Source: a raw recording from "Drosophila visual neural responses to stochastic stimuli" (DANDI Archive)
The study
The authors image motion-detection neurons in the optic lobe of living fruit flies during visual stimulation. They alter ion channel expression in single cell types to ask how input timing sets the speed tuning of motion detection. T4 (light edges) and T5 (dark edges) are direction-selective; Mi4 is one inhibitory input to T4.

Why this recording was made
It is one of many, from a female that its label suggests is a genetic control (Mi4 driver, no manipulation). T4 and T5 express GCaMP6f, which brightens as calcium rises. Two-photon imaging, 930 nm. Left: fluorescence, fixed contrast. Right: dF/F against each pixel's 25th percentile in this clip, from -47.7% (black) to +316.1% (white), dim pixels damped. The clip covers 0 to 59.69 s, raw frames 1-780 of 12762, four averaged per frame (about 0.31 s each, using the stated 13 Hz; the series header says 3 Hz, taken to be an error). 1 px smoothing; enlarged 2x. Stored frames appear already motion-corrected, so black margins and jumps can occur; 9 raw frames were moved back. No bleaching correction. Stripes or uniform flicker are probably stray stimulus light. Scale and the stimuli shown are not recorded; orientation may be rotated or mirrored. The clip was not chosen for its content and may be uneventful.
Question for this recording: does fluorescence in these neurons change during the clip, and if so, where and when?

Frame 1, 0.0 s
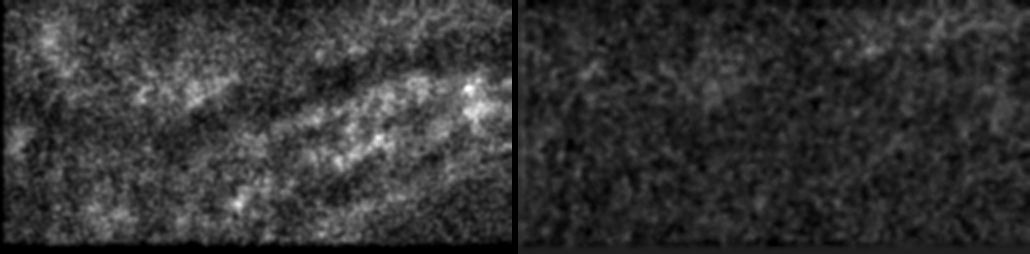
T4 and T5 neurons compute the direction of visual motion in each column of the fly's eye. In other work, T4 dendrites in the medulla combine excitation from Mi1 and Tm3 with inhibition that includes Mi4, while T5 dendrites in the lobula read dark-edge inputs. Each cell responds best when these differently timed signals arrive in the order set by its preferred direction, then sends an axon to one of four lobula plate layers, each devoted to one cardinal direction. The study alters ion channels in single inputs to ask whether their timing sets speed tuning; this fly, apparently an unmanipulated control, would show the normal behaviour.

The GCaMP6f-labelled neurites here form oblique, roughly parallel bands separated by a dimmer gap, with brighter spots that are probably clustered axon terminals. The bands suggest lobula plate layers, but their identity and preferred directions cannot be assigned from this view, and resting brightness also reflects indicator level and neurite density.

The neurons appear mostly near resting calcium: dF/F is low and grainy, consistent with photon noise, and the boxed neuropil has no organized activity. Only a faint elevation follows the outermost upper band, perhaps modest activity there, though one frame cannot separate this from slow baseline drift.

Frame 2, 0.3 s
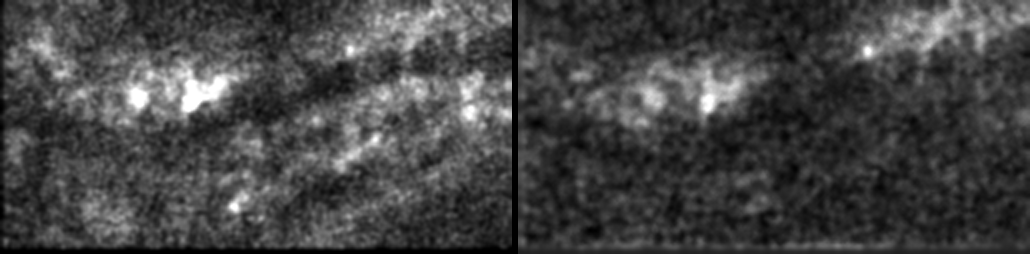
T4/T5 neurites along the outermost band have become active while their neighbours stayed near rest. Within about 0.3 s, GCaMP6f dF/F climbs in two stretches that line up obliquely: a clump of terminal-like spots, with one near the top of the display range, and a more diffuse segment farther along the band. The stretch between them responds little, and the deeper parallel bands show no comparable rise.

Calcium probably entered through voltage-gated channels as these cells depolarized. Uniform stray light would have lifted every band, and the deeper bright spots stay recognizable, so a large focus shift is unlikely. If the bands are lobula plate layers, such selectivity fits motion in that layer's preferred direction, with the gap reflecting columns not driven or sparse labelling. T4 and T5 share these layers, so edge polarity cannot be read here. The faint elevation noted at 0.0 s was plausibly the start of this response.

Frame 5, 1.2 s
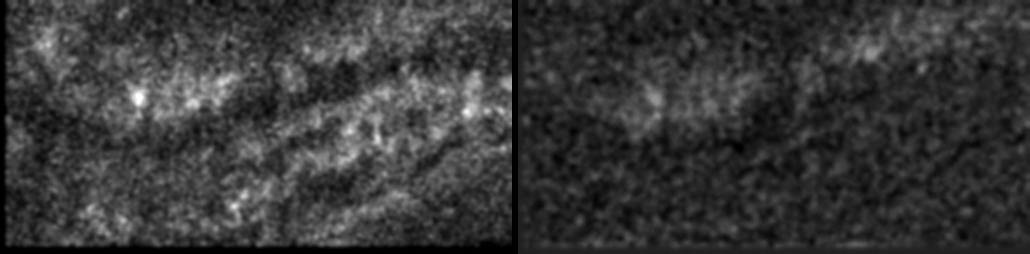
The outer-band T4/T5 neurites pass the peak of a calcium transient and are well into its decay by 1.2 s. The diffuse far stretch is highest at 0.3 s and the terminal-like clump at about 0.6 s. At 1.2 s both still hold about 40% of their peak GCaMP6f rise, so they are not yet at rest. The clump's signal halves in roughly 0.3-0.5 s, a pace that calcium pumping, buffering and dye unbinding could set on their own, so the drive probably ended around 0.6-0.9 s.

The terminals did not peak together. One spot in the clump led at 0.3 s, its neighbour took over at 0.6 s and outlasted it, and in the other stretch the diffuse part faded before the spot at its end nearest the clump. Taken with the earlier peak of the far stretch, activity seems to pass along the band. Because lobula plate layers are retinotopic, this order could reflect an edge or pattern crossing neighbouring columns, although small residual tissue movement could mimic part of it. The deeper bands still show no comparable rise, apart from one spot that flickered at 0.3 s, which strengthens the case for layer-selective drive.

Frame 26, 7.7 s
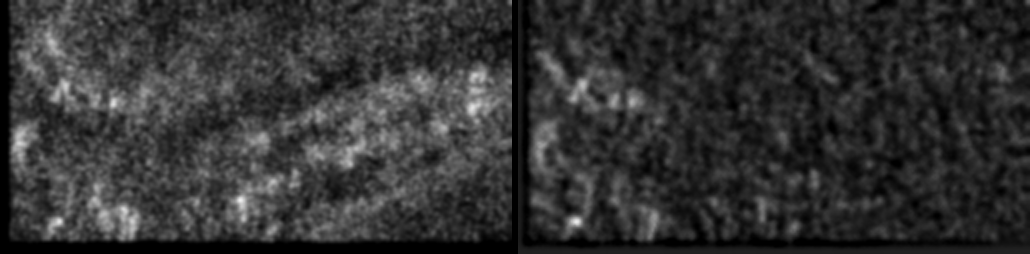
The outer-band T4/T5 neurites return to rest and stay quiet for several seconds. GCaMP6f dF/F keeps falling at about the pace of the first second, to roughly a quarter of its peak in the clump at 1.5 s and a faint trace at 2.5 s, and is indistinguishable from noise by 3.4 s. Such a smooth fall needs no further drive after about 0.9 s: calcium clearance and dye unbinding are enough. The outer band also dims back into the neuropil while the deeper bands keep their resting brightness, so its earlier prominence was mostly calcium rather than dense labelling.

At 7.7 s a second response probably begins. Compact spots and an arc of short streaks brighten at one end of the labelled neuropil, within 0.3 s and across several bands rather than along one layer. The image has slipped slightly sideways and the spots look doubled, so some brain movement is present. Yet the parallel bands keep their resting texture, which a shift in depth large enough to bring in new neurites should alter. Local calcium entry is therefore the likelier cause, with movement still possible.

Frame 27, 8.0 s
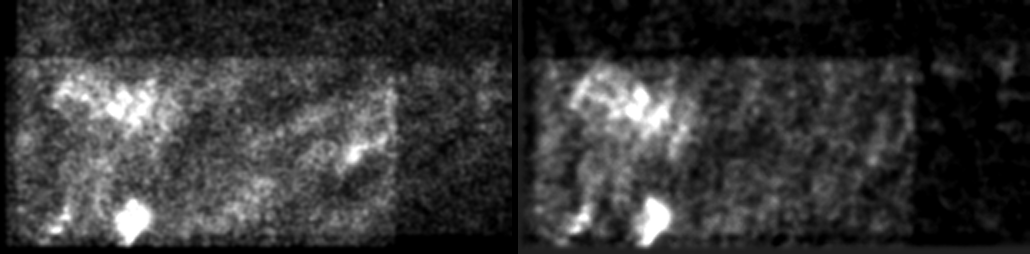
The T4/T5 neurites at this end of the neuropil brighten strongly within 0.3 s, while the stored image is also displaced, so calcium entry and movement have to be separated. A rectangular step in brightness, with dim strips beyond it, shows that raw frames with different alignments were averaged here; the low dF/F in those strips is not inhibition.

Within the rectangle, the arc and spots of 7.7 s have grown into a saturated terminal-like cluster, and a compact, very bright body has appeared near the opposite edge of the neuropil. The body could be a soma, a large terminal or a neurite bundle. Growth from sites that already carried weak GCaMP6f signal 0.3 s earlier fits a rising calcium response, but the mixed alignments leave this moment hard to read.

The displacement may be a real jolt, as from a muscle contraction, though behaviour is not visible. It could also be an alignment error, since these stored frames appear already motion-corrected and terminals that brighten suddenly can mislead such a correction. Whether the bands keep their resting texture once alignment is uniform should help decide.

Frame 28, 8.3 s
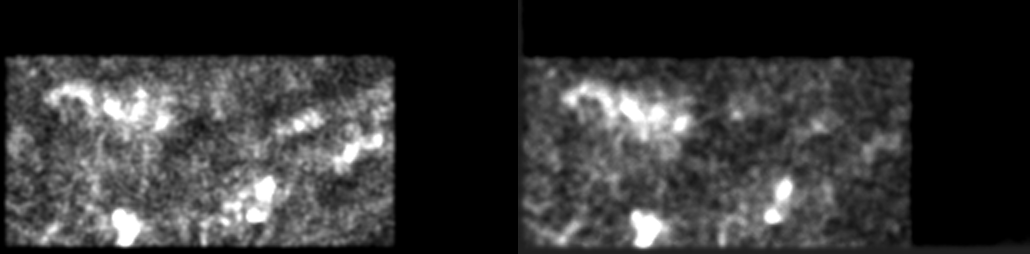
The T4/T5 neurites are probably responding with calcium at one end of the neuropil, and the activity is spreading to deeper terminals. The imaged rectangle is now sharp-edged, so the averaged raw frames share one alignment; the empty margins are missing data, not silent neurons. Inside it the parallel bands lie in their usual places with nearly their usual texture, which makes a large change of depth unlikely.

The arched neurite and its chain of terminal-like spots, blurred at 8.0 s, resolve into distinct varicosities, as an active axon with terminals along it would look. The compact bright body stays in nearly the same place. Two adjacent spots along a deeper band become newly bright in GCaMP6f, and segments farther along the bands also brighten, with less dF/F because they start from a higher resting level.

Some movement clearly accompanied this, in the tissue or in the alignment, and a modest focus shift could still exaggerate some of these spots. A fade at the pace of the 0.6-1.5 s decay, while the bands stay fixed, would favour calcium.

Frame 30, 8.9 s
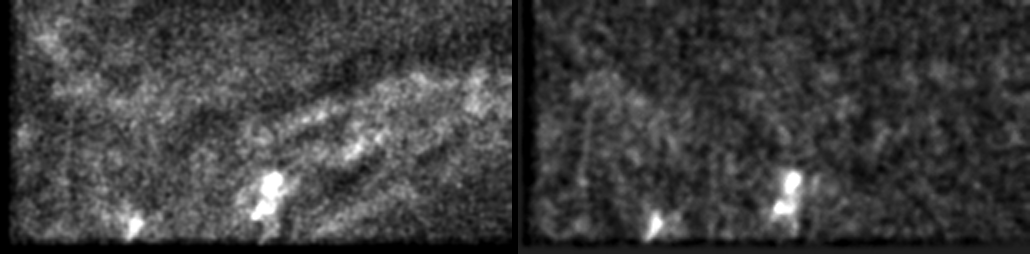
The T4/T5 response is moving on from the end where it began. The arched neurite and its varicosities fade to a thin streak at 8.6 s and to a faint trace by 8.9 s, losing about half their GCaMP6f signal in each 0.3 s. That is close to, or slightly faster than, the decay of the outer-band response after 0.6 s, so ordinary calcium clearance can explain it. The compact body falls more slowly to a small remnant.

The deeper pair behaves differently: it swells to a peak at 8.6 s and is still bright at 8.9 s, as the arched neurite goes dark. Neighbouring groups peaking in turn fit a stimulus crossing retinotopic columns better than one movement of the brain, which should alter them together. The parallel bands lie where they did at rest and at 8.3 s, and the full field is back. A small remaining depth offset cannot be excluded.

Meanwhile dF/F has risen a little everywhere, even in weakly labelled tissue. A rise that ignores labelling is probably stray stimulus light, so the display may be brightening as these cells respond.

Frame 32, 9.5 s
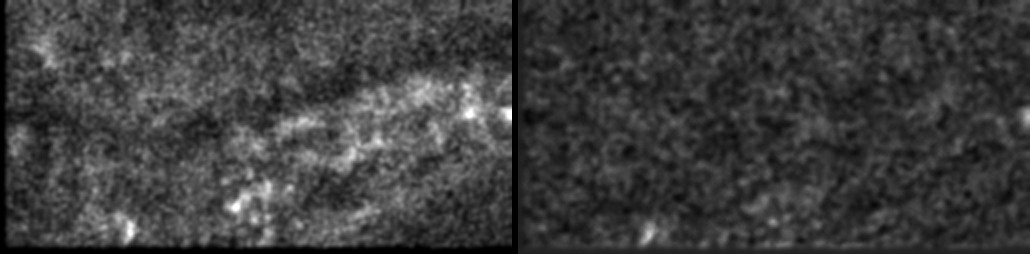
The deeper pair of T4/T5 terminals loses its calcium signal while other terminals take over. Its GCaMP6f rise falls by more than a third at 9.2 s and again by nearly half at 9.5 s, with the bands fixed and their texture unchanged. That resembles the decay of the outer-band response after 0.6 s, so calcium clearance and dye unbinding after a brief burst of entry explain it well. As the pair dims, a thin curved neurite beneath it becomes distinct; it joins the pair and is probably the axon or branch that carries these terminals.

A spot at the cut-off far end of the neuropil had begun to brighten by 8.9-9.2 s and is brightest at 9.5 s. Tissue entering the field there could contribute, but its turn comes after the arched neurite and the deeper pair, which fits activity travelling along the neuropil. The compact remnant persists, dimmer. This strengthens the local-calcium reading of 8.9 s.

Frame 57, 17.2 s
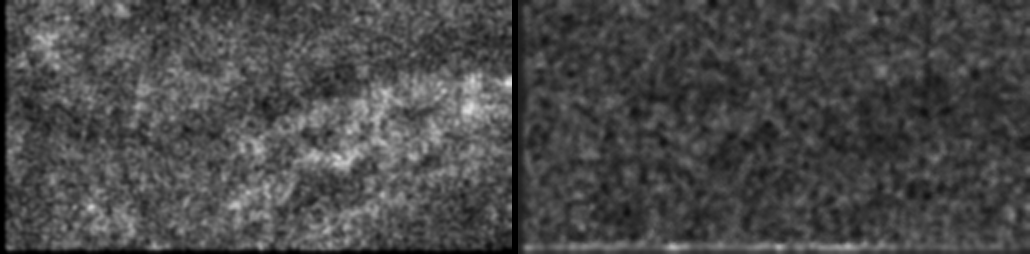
The T4/T5 neurites finish their sequence of local responses and then rest. After 9.5 s the spot at the cut-off end fades, while at 10.2-10.5 s a thin process crossing the dim gap brightens in GCaMP6f together with a spot at the near end of the bands; both are nearly gone by 11.1 s. A process and terminals flaring for under a second fit local calcium entry. The compact remnant has a weak second rise at 10.2-10.8 s, then fades by about 11.7 s. From then to 17.2 s no group of terminals stands out, and the resting pattern persists.

The larger change is field-wide. dF/F climbs until about 12.5 s and then holds steady, by the same amount in dim tissue as in bright bands, which therefore stand out less. Calcium would add most where GCaMP6f is densest, so this is stray light from a display that has probably brightened and stayed bright.

The neurons respond while the light is changing and fall silent once it is constant. In other work T4 and T5 hardly respond to full-field flashes [PMC13211874], so a moving bright edge is a plausible cause of the sequence.

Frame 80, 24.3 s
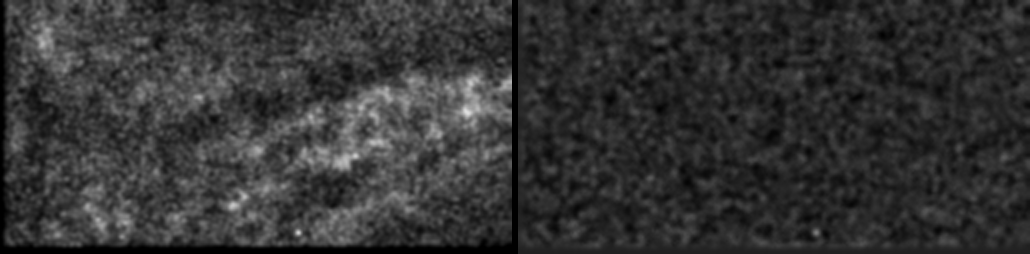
The T4/T5 neurites remain at rest through 24.3 s. The parallel bands and their brighter terminal-like spots persist, and none shows a GCaMP6f transient like the outer-band response near 0.6 s. The bright cluster toward the cut-off end of the outer band keeps its place with no matching dF/F rise, so its prominence probably reflects dense labelling or steady resting calcium.

What does change is field-wide. From about 20.6 s dF/F falls almost everywhere, including the weakly labelled gap, about halfway by 22.8 s and nearly complete by 24.3 s, while the bands stand out more clearly. A fall in calcium or bleaching should mainly dim labelled neurites, so less stray stimulus light is likelier than inhibition. The decline takes seconds, so the display may have darkened progressively rather than at once.

Unlike the brightening from about 8.9 s, this darkening drew no visible response. T5 cells prefer moving dark edges, so either no dark edge moved in the preferred direction of these columns or the darkening lacked effective motion. A tiny deep spot at 24.3 s could be a terminal or noise; whether it persists should help decide.

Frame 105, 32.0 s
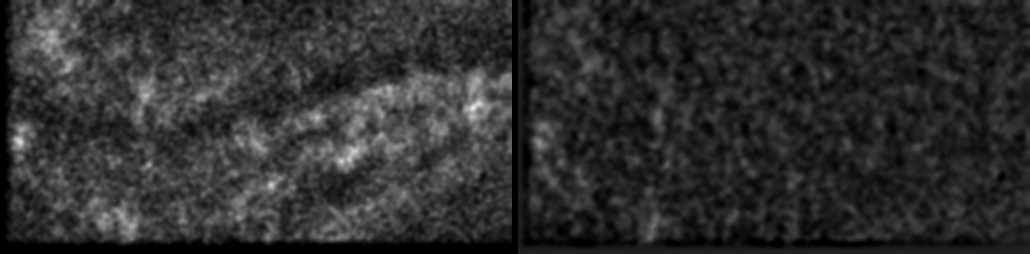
The T4/T5 neurites stay at rest until 31.7 s, then at 32.0 s a weak response probably begins at the end of the neuropil away from the bright outer-band cluster. The field-wide loss of stray light is complete by about 25.5 s, and the bands and their terminal-like spots hold their pattern. The tiny deep spot at 24.3 s is gone by 25.5 s, so it was probably noise or a very brief event.

At 32.0 s a spot at the field edge gains modest GCaMP6f dF/F, as do a thin streak running across the bands and a short deep streak below it. This happens at the same end of the neuropil as the start at 7.7 s, and 24.3 s after it, which suggests a stimulus repeated on a fixed cycle. The image again slips slightly sideways, so the fly may move each time the stimulus appears. But the bands keep their resting texture, so a change of depth is not evident and calcium entry is the likelier source of the new spots. The bright outer-band cluster shows no matching rise.

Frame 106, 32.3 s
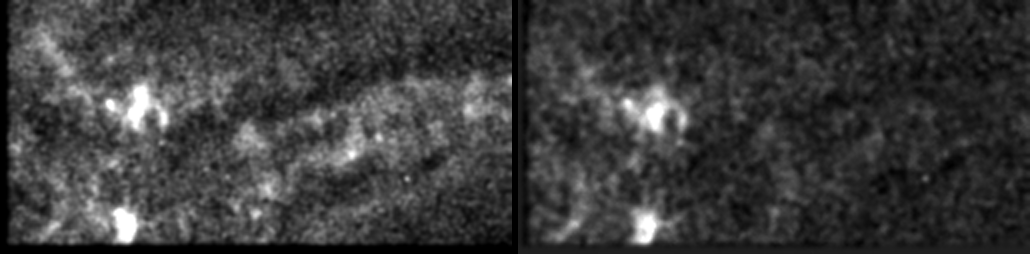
T4/T5 structures at the end of the neuropil away from the bright outer-band cluster become much brighter within 0.3 s, most likely because calcium enters them. The faint streak that crossed the bands at 32.0 s is now a compact GCaMP6f-bright cluster with a thin neurite looping beside it. The short deep streak is now a bright body, and dF/F in both reaches the top of the display range.

Both lie at nearly the same places as the arched cluster and body of 8.0-8.3 s, 24.3 s earlier, so at least partly the same terminals are probably being driven again. This time the frame is not displaced and the parallel bands keep their place and resting texture, which argues against the large movement that could be blamed at 8.0 s. The looping shape could belong to a neurite or the rim of a cell body.

A repeated twitch of the fly, shifting the brain slightly each time the stimulus returns, could still contribute. Its effect would have to be local, since neurites a short distance away hardly change.

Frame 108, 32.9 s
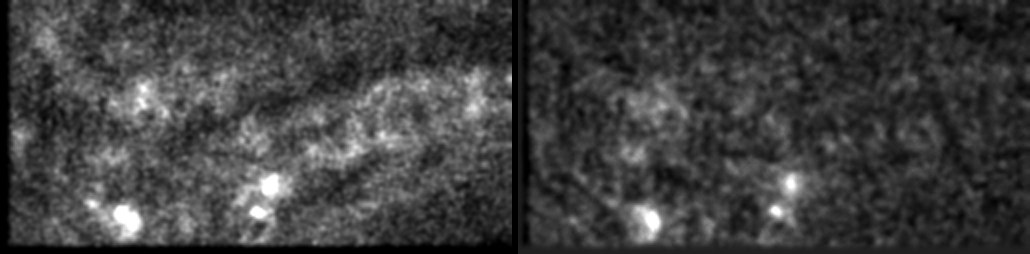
The T4/T5 response passes from one group of terminals to the next. The GCaMP6f-bright cluster is still near the top of the dF/F range at 32.6 s, when its loop breaks into separate spots, and drops to a faint haze by 32.9 s. Averaged over the whole cluster the signal falls by nearly half in that 0.3 s, no faster than the outer-band response fell after 0.6 s, so ordinary GCaMP6f decay can account for it. Several small spots appear only briefly at 32.6 s, when slight image jitter also leaves streaky texture.

The deep body keeps its brightness, and two adjacent deep terminal-like spots emerge at 32.6 s and are strongest at 32.9 s. They sit where the deeper pair of 8.3-8.9 s sat, and again they light up just after the first cluster. The same places in the same order, one stimulus cycle apart, fit an edge or pattern crossing retinotopic columns. The bands stay in their usual focus, so repeated displacement in depth is a weaker explanation, though not excluded.

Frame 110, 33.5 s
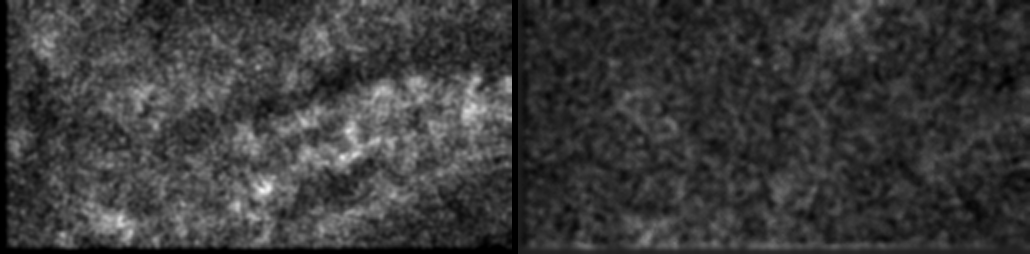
The first T4/T5 groups are clearing their calcium. At 33.2 s the deep body is still very bright in GCaMP6f but has changed from a compact blob to a forked shape, as if two branches now outlast the rest, while the deep pair has begun to dim. By 33.5 s both are down to between a fifth and a third of their peak. The pair's decline matches the decay of the earlier transients; the body falls somewhat faster, and a small vertical image shift near the field edge may add to that.

The parallel bands, the gap and the bright outer-band cluster look as they did throughout 32.3-32.9 s. Their texture was not lost and then restored, so a return from another depth is not what ends this response. Modest spots remaining where the pair and body were suggest that labelled processes lie there at rest.

By 33.5 s a faint patch appears beyond the gap, on the weakly labelled side. It follows the deep pair in time and could be the next group of neurites to be driven, though it is weak.

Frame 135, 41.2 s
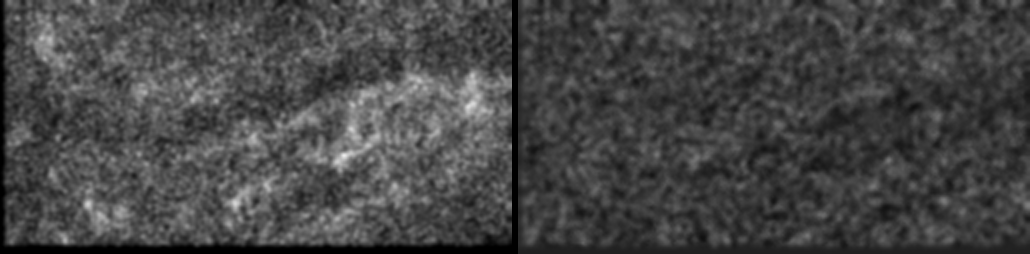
T4/T5 terminals farther along the neuropil become active one group after another, then all rest. The patch beyond the gap lingers to about 34.5 s, when a terminal-like spot in the middle of the bands flares in GCaMP6f and then fades over about 0.6 s. At 34.8-35.1 s spots beside the bright outer-band cluster peak, the larger cut off by the field edge, and are mostly gone by 35.7 s. From 36.0 s a process crossing the dim gap brightens weakly, and at 37.5 s it flares together with spots on the outer band; by 38.5 s all are dark.

The bands keep their place and texture throughout, so these are probable calcium responses. The process leading to the spots could be an axon and its terminals depolarizing together. The same process was bright at 10.5 s, so this cycle repeats several sites of the last, though the later steps come more slowly.

During the sequence dF/F rises across the whole field, levelling off near 37.8 s, and the bands then stand out less. Stray light that grows as groups fire in turn fits a bright edge moving across the display, driving T4. After it levels off the neurons are silent.

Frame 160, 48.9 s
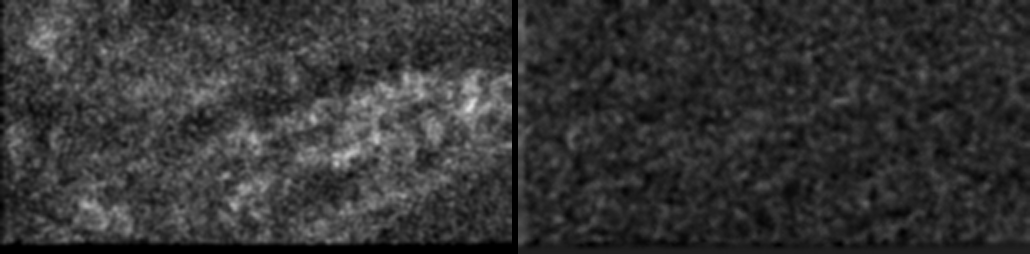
The T4/T5 neurites stay at rest through 48.9 s. The parallel bands, the dim gap and the bright outer-band cluster keep their places, and no group of terminals shows a GCaMP6f rise like those at 34.8 and 37.5 s at any moment of this stretch. The cluster's internal spots vary with no matching dF/F response, so photon noise and slight movement explain them better than firing. A pinpoint in the gap at 42.5 s does not recur and is probably noise.

The only sustained change is field-wide. dF/F stays raised until about 45.5 s, then falls over several seconds, about halfway by 48.3 s, in the weakly labelled tissue as well as the bands, which stand out more clearly again. This repeats the decline that began at 20.6 s after nearly the same interval that separates the responses of 7.7 and 32.0 s, so stray light from a cyclic stimulus is now much the best explanation.

As before, these columns answer the brightening and not the darkening. A dark edge moving in their preferred direction should drive T5, so the darkening probably lacked effective motion for the cells sampled here.

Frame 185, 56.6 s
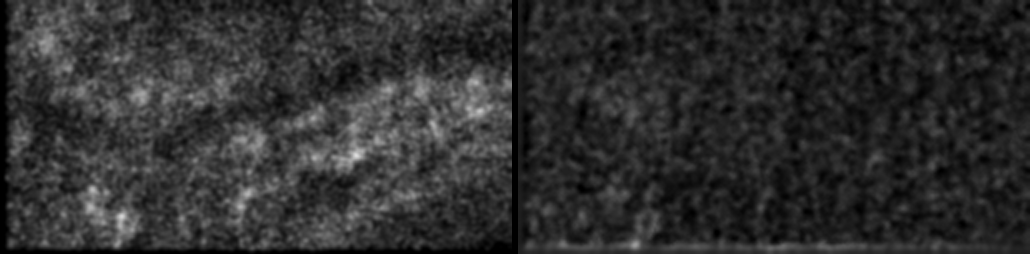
The T4/T5 neurites rest until about 56.3 s, when a third response probably begins. The field-wide loss of stray light is complete by about 50 s. At 50.2 s a thin line of GCaMP6f dF/F follows the outer band's border with the dim gap, but the image slips along the same moment and no terminals brighten, so a sideways shift of the band's edge is the likelier cause. A thin trace at 51.4 s is weaker still.

By 56.6 s two deep terminal-like spots, at the end of the neuropil away from the bright outer-band cluster, become brighter and sharper, with modest dF/F, and a diffuse patch rises weakly on the outer side. One of the deep spots lies where the compact body appeared at 8.0 and 32.3 s, and the timing is 24.6 s after the start at 32.0 s. The same site at the same point of the cycle makes a renewed visual response likely. A small movement locked to the stimulus remains possible, but the bands show no loss of their resting texture.

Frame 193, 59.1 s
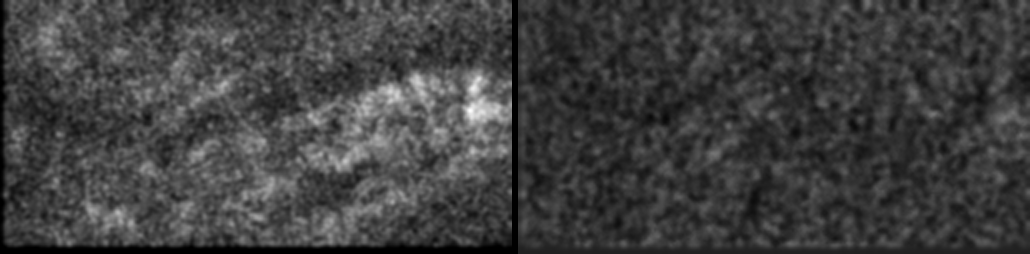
The third T4/T5 response sweeps along the neuropil, weaker than the first two but at the same sites. The deep spot at the body's position and the diffuse outer patch peak at 56.9 s. The deeper terminal pair follows at 57.2 s, a stretch of the main band at 58.2 s, and the end of the bright outer-band cluster at 59.1 s. GCaMP6f rises in the early sites are about as strong as half of those near 8 and 32 s or better, well above noise, while the later ones are modest.

The bands keep their place and resting texture meanwhile, so tissue tilting through focus is a weak explanation. In a retinotopic neuropil this order fits a pattern crossing columns, and it repeats the start of the sequences that began at 7.7 and 32.0 s: one end first, then the deep pair, then sites toward the cluster. The smaller size could reflect adaptation, a different stimulus or a slight focus difference.

Stray light also rises field-wide, about halfway to its earlier plateau by 59.1 s, as it did during both earlier responses.

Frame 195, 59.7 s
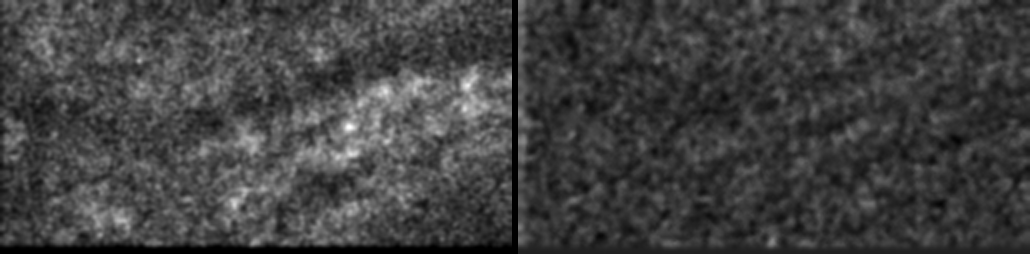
The T4/T5 response is fading, or pausing, as the clip ends. The weak GCaMP6f rise at the bright outer-band cluster's end falls at 59.4 s and is gone by 59.7 s, a pace that calcium clearance can explain. At 59.4 s a faint patch beyond the dim gap shows modest dF/F and is weaker by 59.7 s; a tiny deep spot at the opposite end of the neuropil vanishes as fast and may be noise. At 59.7 s a terminal-like spot midway along the main band brightens slightly, with only a thin dF/F trace beside it.

This mid-band flicker does not count against a pattern crossing columns. The field of view ends at the cluster, so activity could have moved on out of sight, and at 37.5 s too sites on the outer band fired after those beside the cluster. But these last changes are small and could include noise.

Stray light is still above its resting level and has not yet reached its earlier plateau, so the stimulus was probably still running when the clip stopped, and the end of this response is not seen.

